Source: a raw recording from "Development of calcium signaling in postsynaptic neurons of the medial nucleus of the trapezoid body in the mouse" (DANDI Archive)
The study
The MNTB is a relay of glycinergic neurons in the auditory brainstem, each driven by a giant glutamatergic synapse, the calyx of Held. The authors image calcium in brainstem slices from mice aged one day to three weeks, spanning hearing onset at about day 12, while giving transmitter receptor agonists or trains of electrical stimuli.

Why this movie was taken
It is one of many recordings made to compare receptor-driven calcium signalling across ages. Here AMPA, an agonist of AMPA-type glutamate receptors, is applied to a slice from a postnatal day 7 mouse (sex not recorded). Widefield fluorescence of GCaMP, brighter when calcium rises. Left: fluorescence, fixed contrast, uncorrected for bleaching. Right: dF/F against each pixel's first 40 s, smoothed, roughly corrected for bleaching; black -4.7%, dark grey no change, white +14.2%. 100 frames over 0 to 595 s, about 6 s apart (every second raw frame, pixels binned 4x4). Drug times and dose are not stored, and scale is not recorded. Motion is uncorrected: paired light and dark edges at right suggest tissue movement, slow darkening may be bleaching, and bands or uniform shifts may be optical. The picture may be rotated or mirrored. The recording was not selected for its content and may be uneventful.

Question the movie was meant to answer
Does fluorescence in MNTB cells change during a recording with AMPA application at this age, and if so when, where and in how many cells?

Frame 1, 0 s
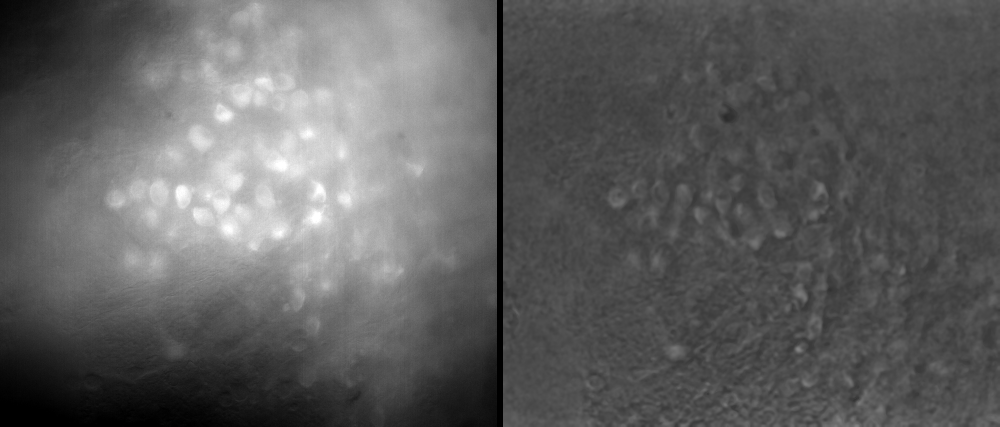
The principal neurons of the MNTB lie here as a cluster of round to oval, closely spaced cell bodies, roughly 40 of them distinct, with blurred glow from GCaMP-expressing tissue out of focus. Each normally receives one calyx of Held, whose glutamate opens AMPA and NMDA receptors on the soma; the neuron then fires and releases glycine onto its targets, turning excitation into well-timed inhibition. At postnatal day 7, before hearing onset, the calyx is known to be still maturing, and input comes from spontaneous cochlear activity, which a slice has lost.

Bath AMPA bypasses the calyx and acts on the receptors directly. Depolarisation should open voltage-gated calcium channels, and any AMPA receptors lacking GluA2 could admit calcium themselves; pumps, exchangers and stores would then clear it.

For now the neurons appear to be near rest. Their unequal GCaMP brightness probably reflects expression, focal depth and resting calcium, so bright somata need not be active. Relative to the first 40 s, the cluster is almost unchanged: a few somata and rims are slightly lighter, a few darker. Because many of these follow cell edges, small tissue shifts or early bleaching explain them as well as calcium does. No coordinated response is evident.

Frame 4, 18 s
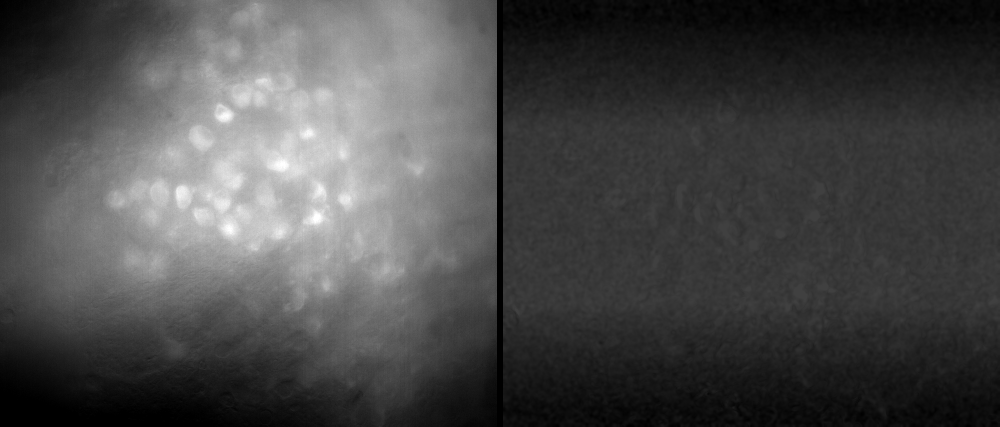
The principal neurons stay near rest, with no sign yet that AMPA receptors have been engaged. Every soma keeps its relative GCaMP brightness, and none rises above its neighbours. An agonist reaching the nucleus should lift calcium in the cell bodies more than in the tissue between them, yet by 18 s the two are almost indistinguishable in dF/F. The darkening above and below the cluster runs across the full width of the field, through cells and neuropil alike, so it is optical rather than a fall in calcium.

The light and dark rims seen at 0 s fade steadily over these 18 s. This favours a slow sideways drift of the slice over the earlier alternative of somatic calcium: the cells are passing through their average baseline position, where displacement rims cancel. A small early decline in a few cells cannot be excluded, and the flatness is partly built in, since this moment lies mid-baseline. Either AMPA has not arrived, or any response is too small to see.

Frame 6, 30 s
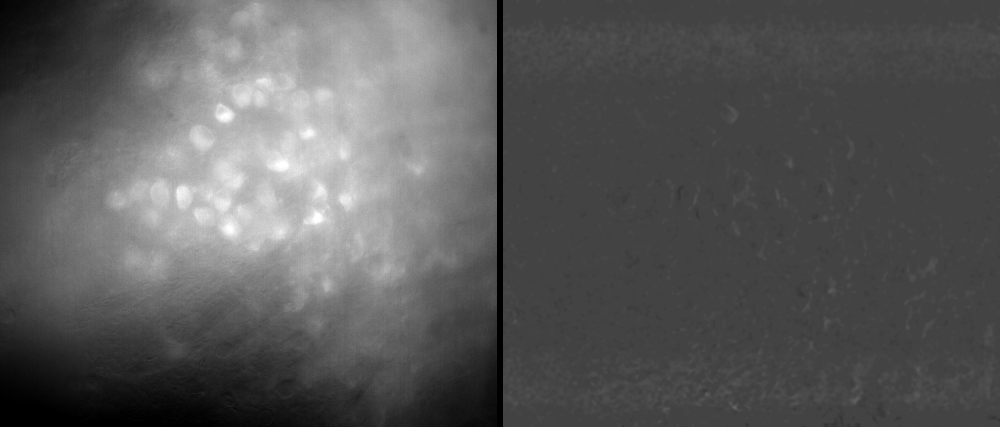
The principal neurons still show no calcium response that could be credited to AMPA. Their somata keep the same relative GCaMP brightness. The dF/F changes that emerge between 24 and 30 s are thin crescents along cell borders, not filled cell bodies, and several are light on one flank with a dark partner on the other. AMPA receptor-driven calcium entry should brighten the cytoplasm of a whole soma, so these rims suggest that the slice is drifting slightly. One bright soma at the upper edge of the cluster lightens along one side from 24 s; a small rise there cannot be ruled out, but a displaced edge is likelier.

The rims return because the same slow drift has carried the slice on beyond its average baseline position, which it passed near 18 s. The full-width bands have turned from dark to slightly light, through cells and neuropil alike, which confirms that they are optical. AMPA has probably not yet reached the cells.

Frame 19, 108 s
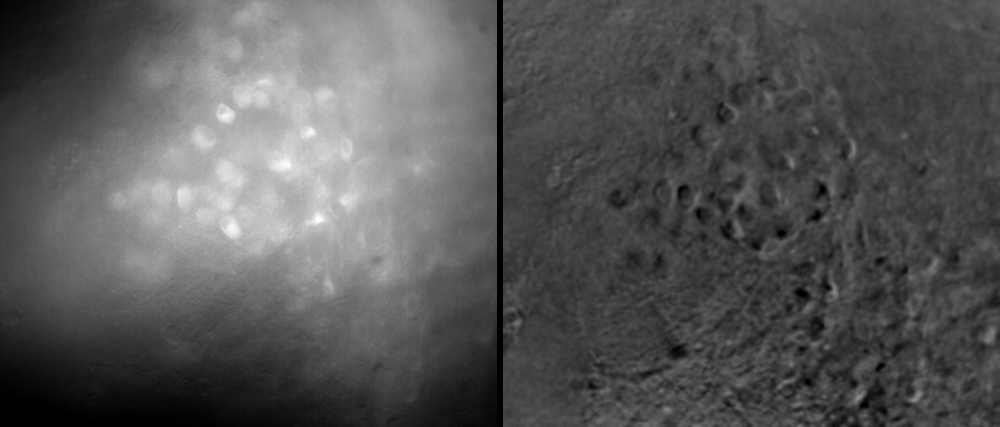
The principal neurons still show no AMPA-driven calcium rise by 108 s; the main change is that many somata dim relative to their baseline. From about 54 s, roughly 15 to 20 cell bodies darken in dF/F, steadily and without a sharp onset, often with a light rim on one flank. A real fall in resting calcium would darken whole somata without such rims. Instead, several cell bodies at the cluster's tapering end and lower border blur into the surrounding glow, while one on the opposite side becomes crisper, so the slice is probably moving in depth as well as sideways. Coarse texture also grows in tissue outside the cluster. Bleaching may add to the dimming.

The soma at the upper edge that lightened along one side is now mostly dark with a light flank, which supports displacement over a calcium rise. Tissue swelling could cause such movement, but nothing here ties it to AMPA. A small response could be masked by this drift.

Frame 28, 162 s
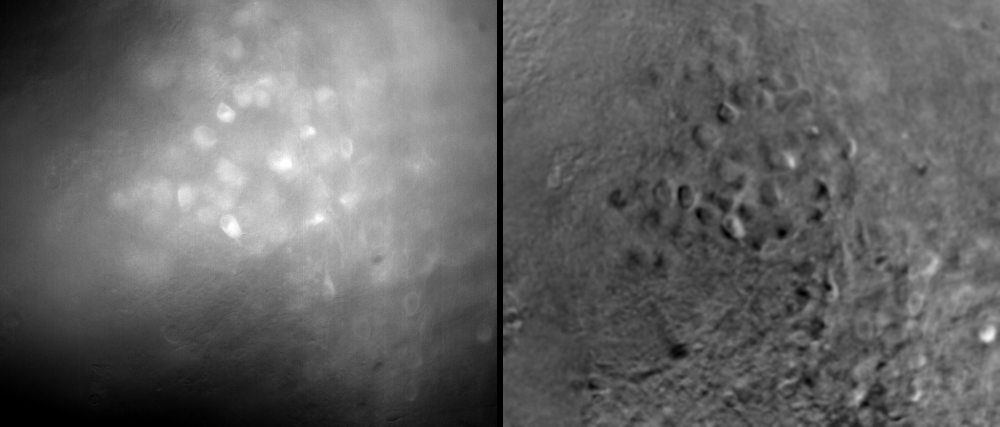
The first plausible response to AMPA begins between about 156 and 162 s, in cells and tissue beside the cluster. Before that, the slice moves little, and one principal neuron at the cluster's upper edge brightens across its soma from 114 to 126 s, then returns by 132 s. No other cell follows it, so this was probably spontaneous calcium entry.

A round soma at the far edge of the field, away from the cluster's tapering end, rises out of its surroundings by 156 s and fills brightly at 162 s. The tissue around it lifts by roughly 3% at 162 s, against about 0.5% on the far side of the cluster, so calcium is probably also rising in neuropil or out-of-focus cells there. One central soma and one at the cluster's lower border brighten too. These cells keep their positions, so GCaMP is probably reporting calcium entry after receptor depolarisation, with agonist perhaps arriving from that side.

The full-width dark band at 156 s is optical. Most cluster somata remain dark, so a general response is not established.

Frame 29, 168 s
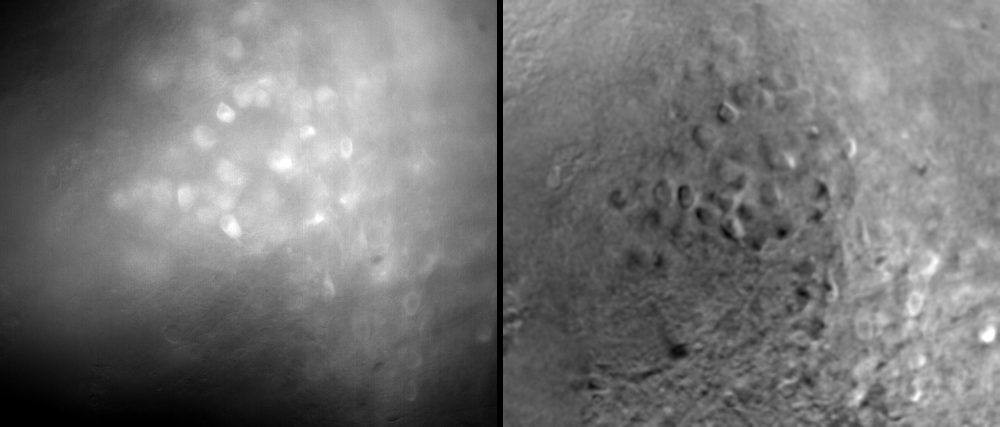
The calcium rise is now spreading through the tissue beside the cluster, and AMPA is the likeliest cause. Between 162 and 168 s the neuropil there lightens strongly, to about 7% above baseline, up to the cluster's near border, while the far side gains less than 1%. Several cell bodies rise above their surroundings without moving: the outlying round soma reaches the display limit, two or more ring-shaped neighbours brighten, and so does a ring-shaped cell at the cluster's near edge. The rings probably reflect GCaMP excluded from nuclei, with calcium rising in the cytoplasm. The diffuse glow may come from dendrites, axons, glia or deeper cells. Two other postnatal day 7 recordings of this dataset labelled AMPA also brighten mainly outside their cell clusters, from about 144 s, which supports a common stimulus over chance.

Within the cluster, the central soma stays raised while the lower-border soma is already fading, so calcium rose only briefly there. Most cluster neurons remain below baseline, perhaps because agonist has not reached them or because drift hides small rises.

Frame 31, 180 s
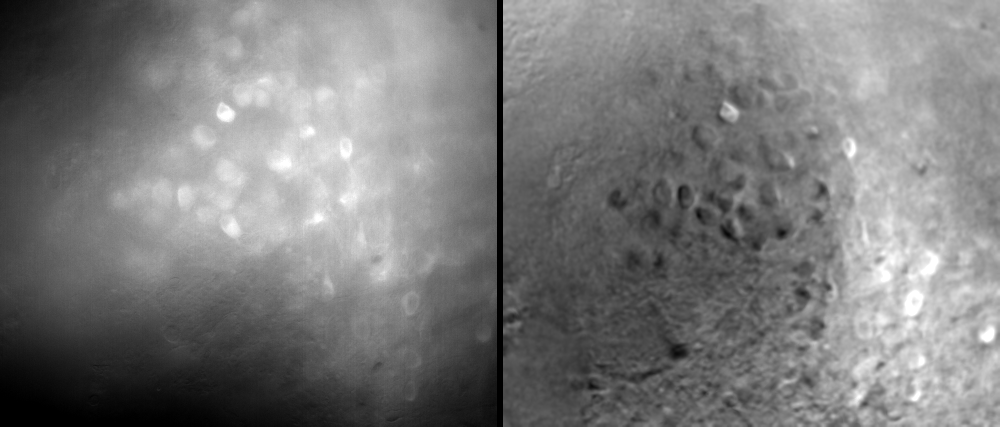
Calcium is still rising in the tissue beside the cluster, to nearly 10% above baseline, and by 180 s it has also risen in one principal neuron well inside the cluster's span. The soma at the upper edge, dark with a light flank at 168 s, lightens at 174 s and then fills across most of its body without moving. This is probably calcium entry, and its timing fits AMPA receptor-driven depolarisation, although the same cell brightened alone at 114–126 s and may be spontaneously active. The central soma's rise has meanwhile largely faded.

A ring-shaped outlying cell rises steeply by 174 s and stays high, its neighbours and the ring-shaped cell at the cluster's near border brighten, and the first round soma remains high. Such persistence suits continuing receptor activation better than isolated spontaneous transients.

The diffuse rise stops rather abruptly at the near border, perhaps marking a change in tissue or labelling. Because the upper-edge neuron responds while cells between it and that border stay dark, a simple advancing drug front cannot explain everything; depth, sensitivity or drift masking may differ between cells.

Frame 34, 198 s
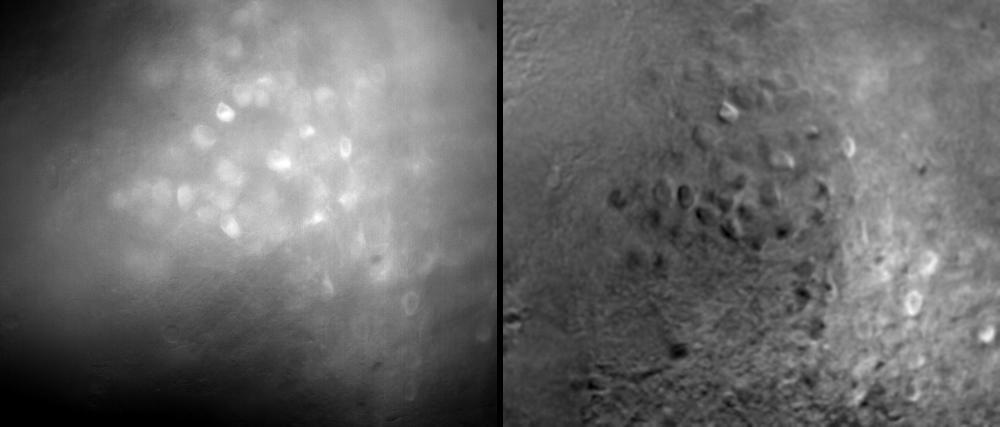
The calcium rise beside the cluster has peaked and is now being cleared. The diffuse signal there was greatest at about 174–186 s and has lost roughly a third of its excess over the far side by 198 s. The outlying ring-shaped cells fade with it but keep most of their contrast against their own surroundings, so the calcium they hold above the neuropil is falling more slowly than the diffuse signal. Full-width dark bands, clearest at 198 s, exaggerate the dimming at top and bottom.

The upper-edge principal neuron dims a little without moving and stays above its surroundings. AMPA may be washing away, or receptor desensitisation and calcium-channel inactivation may be reducing entry while pumps and exchangers, including mitochondria, remove calcium; the movie cannot separate these.

The central soma that brightened at 162–168 s rises again across more of its body by 192–198 s, with little displacement. A second calcium rise is likelier than drift, and could be renewed firing or a late response. Most cluster neurons remain dark, with no new cell recruited.

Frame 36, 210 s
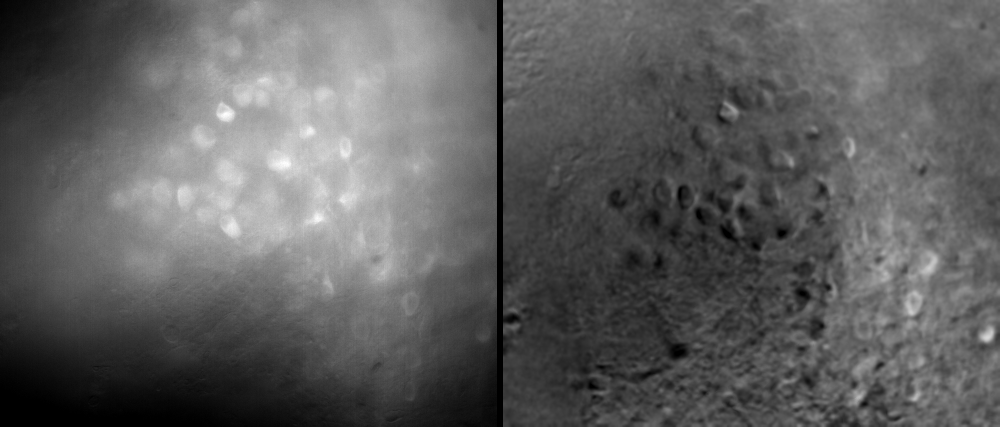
Calcium clearance continues in the tissue and cells beside the cluster, without any new recruitment. Between 198 and 210 s the diffuse signal falls further than the far side does, so the loss is not only optical or bleaching, and about half of its peak excess is now gone. One outlying ring-shaped cell and the ring-shaped cell at the cluster's near border also lose some contrast against their surroundings. The round soma at the far edge keeps most of its own and is still the brightest.

This decline probably reflects pumps and exchangers outpacing a waning entry, with some residual agonist or slow release of calcium from mitochondria; GCaMP's own kinetics are too fast to explain a decline over tens of seconds.

The central soma's second rise is fading slowly, and the upper-edge neuron is dimming but still stands above its surroundings. Their brightness falls without much displacement, which fits clearance. Most principal neurons remain dark, so a cluster-wide AMPA response is still not shown.

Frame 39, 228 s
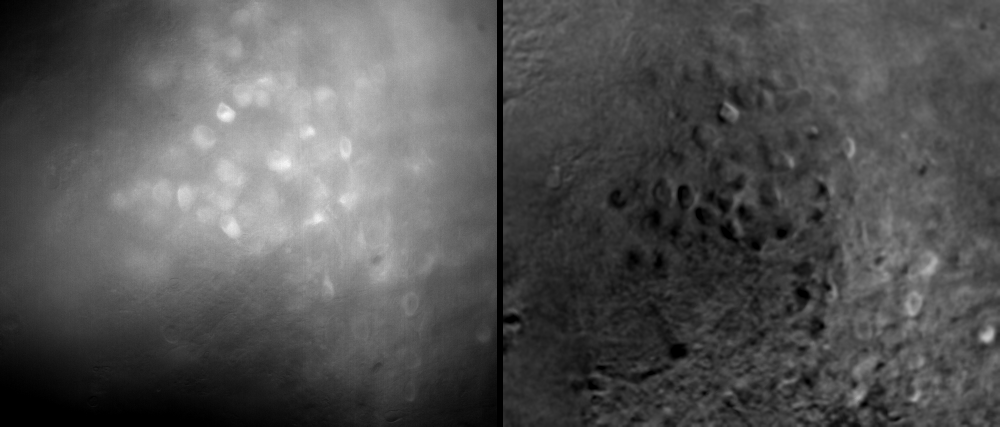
The outlying cells are still clearing calcium, but the decline has become very shallow and no new cell joins the response by 228 s. The two neighbouring outlying cells lose a little more contrast against their surroundings, while the round soma at the far edge stays clearly brightest. Its slower recovery could reflect a larger calcium load, weaker extrusion or continuing entry, and the movie cannot tell these apart. Most of the dimming, at 222 and 228 s especially, spans the whole field, responding or not, so it is largely optical or bleaching.

The ring-shaped cell at the cluster's near border is now lit mainly along one flank, so part of its remaining signal is probably displacement rather than calcium. The lower outlying ring keeps its full outline, which fits cytoplasmic calcium still above baseline.

The principal neurons of the cluster keep the same dark bodies and edge rims. Their lack of rebound as the outlying response fades gives no sign of a delayed AMPA response, though drift could still hide a small one.

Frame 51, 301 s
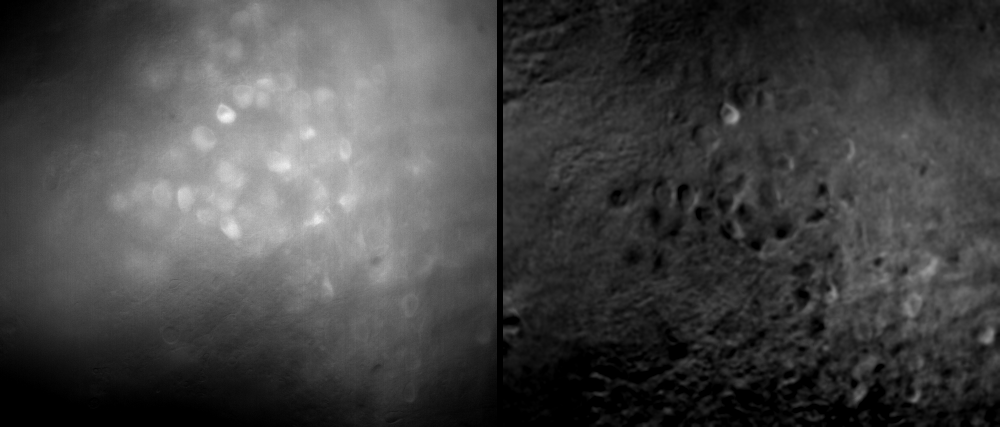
One principal neuron at the cluster's upper edge raises its calcium again while the cells beside the cluster go on recovering. Its soma reaches its highest level so far at 240 s, fades by 264–270 s, then jumps up again at 276 s and stays moderately bright to 301 s, mainly in one part of the cell body. The steps occur within about 6 s while the slice moves little, so they are probably calcium, although the uneven later signal may include some drift. Renewed firing or calcium release from stores could cause them. Because this cell also brightened alone at 114–126 s and now rises with no match in the others, its 180 s rise cannot be securely attributed to AMPA: it may simply be intermittently active or unhealthy.

The outlying cells dim slowly but remain above their surroundings, consistent with incomplete clearance. The ring-shaped cell at the near border is now only a crescent, probably displacement. Most other principal neurons keep their dark bodies and rims, so there is still no cluster-wide response; the broad dark bands at 240 and 301 s are optical.

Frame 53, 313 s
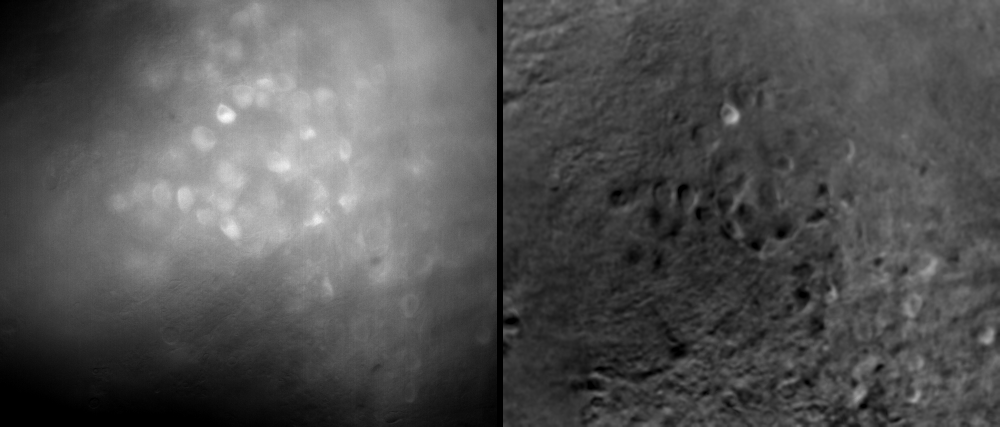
The cells do not visibly change their calcium between 301 and 313 s. The lightening at 313 s reaches top and bottom of the field, including almost cell-free tissue, and lifts cells and neuropil together, so it is optical rather than a second AMPA response.

The upper-edge principal neuron stays elevated through all three frames, still mainly in one part of its soma. Its signal has therefore lasted since 276 s, longer than a brief burst of firing would explain; sustained depolarisation or poor calcium extrusion is possible, with some contribution from drift. The outlying cells keep nearly the same contrast against their surroundings, so their remaining calcium is being cleared too slowly to see over 12 s, or part of what is left is displacement.

The other principal neurons keep their dark bodies and rims despite the brighter background, which again gives no sign of recruitment across the cluster.

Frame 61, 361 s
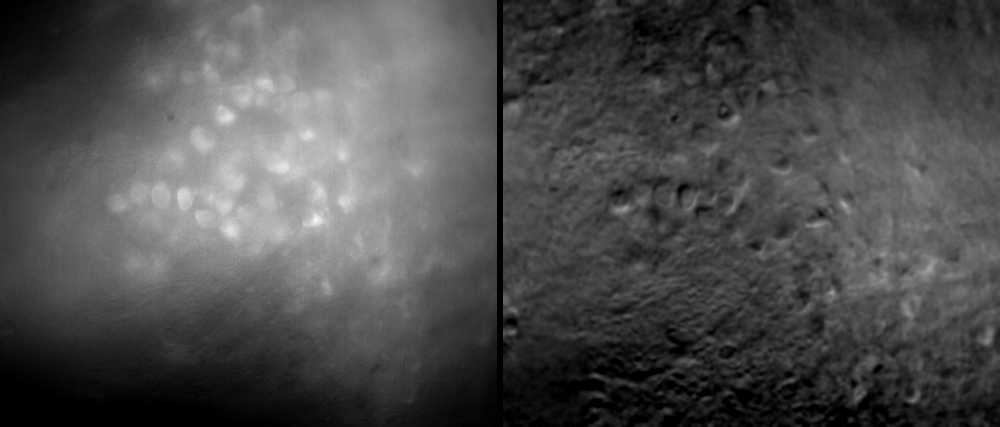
The upper-edge principal neuron is losing the calcium it had held since 276 s. Its soma stays bright to 319 s, dims by 331 s, then shrinks to a light crescent beside a dark body by 361 s. The fluorescence itself also falls, so pumps and exchangers are probably restoring calcium, although displacement shapes the crescent.

Over the same period, many dark somata along the cluster's lower border and near its tapering end return toward baseline. This is probably not a delayed AMPA response: cell bodies at the tapering end become crisper, and several neurons develop matching dark and light flanks. The slice is therefore probably moving back in depth while shifting sideways. This reversal supports my 108 s reading that focus, more than falling calcium or bleaching, caused the earlier dimming.

The outlying cells lose further contrast, consistent with slow clearance plus refocusing. The dark bands at 361 s are optical, and no new neuron clearly responds.

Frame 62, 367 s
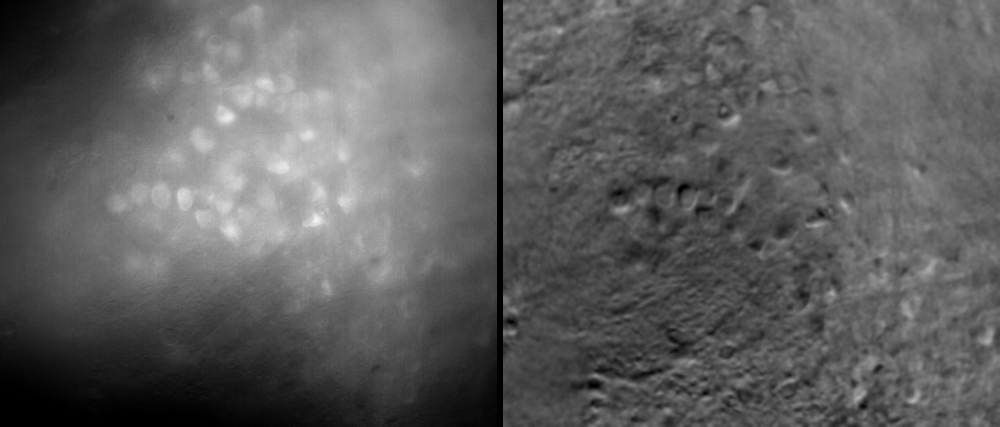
The cells show no visible change in calcium between 361 and 367 s. The upper and lower parts of the field lighten together, through cells, neuropil and nearly cell-free tissue alike. This is the optical band lifting, not a renewed AMPA response.

The upper-edge principal neuron keeps its dark body and light crescent, so the calcium rise it held from 276 s has not returned. Principal neurons elsewhere in the cluster also keep the same paired dark and light flanks, showing that the slice remains displaced from its baseline position but barely moved in these 6 s.

Several cells beside the cluster carry similar paired flanks, so displacement probably accounts for much of their remaining signal. The tissue around them is still slightly lighter than the cluster, which could be residual calcium or uneven bleaching and illumination. The movie cannot separate these.

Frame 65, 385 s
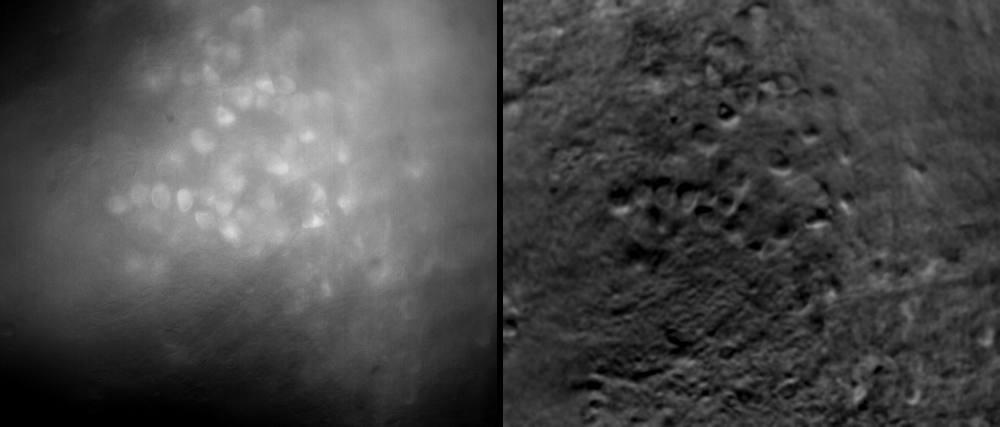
The cells show no convincing calcium change between 367 and 385 s. The abrupt dimming at 385 s lowers principal neurons, outlying cells and nearly cell-free tissue together within about 6 s, by about 2 to 3% and in a smooth gradient across the field. A real fall in calcium would follow cells and tissue borders, so this is optical.

The principal neurons are displaced further. The slice makes its quickest move so far between 367 and 373 s and keeps going to 385 s, and several somata in the cluster's upper part and along its lower border gain a stronger dark upper flank, many with a light lower one. This shared direction across separate cells fits the slice shifting as a whole, whereas calcium entry or clearance would change each soma's body independently.

The upper-edge neuron keeps only its crescent and dims somewhat more than its surroundings, so its earlier rise has not returned; loss of focus may add to this. The outlying cells dim with their surroundings but keep small light patches, which could be slight residual calcium or displacement. No neuron is newly recruited, and nothing here suggests a second AMPA response.

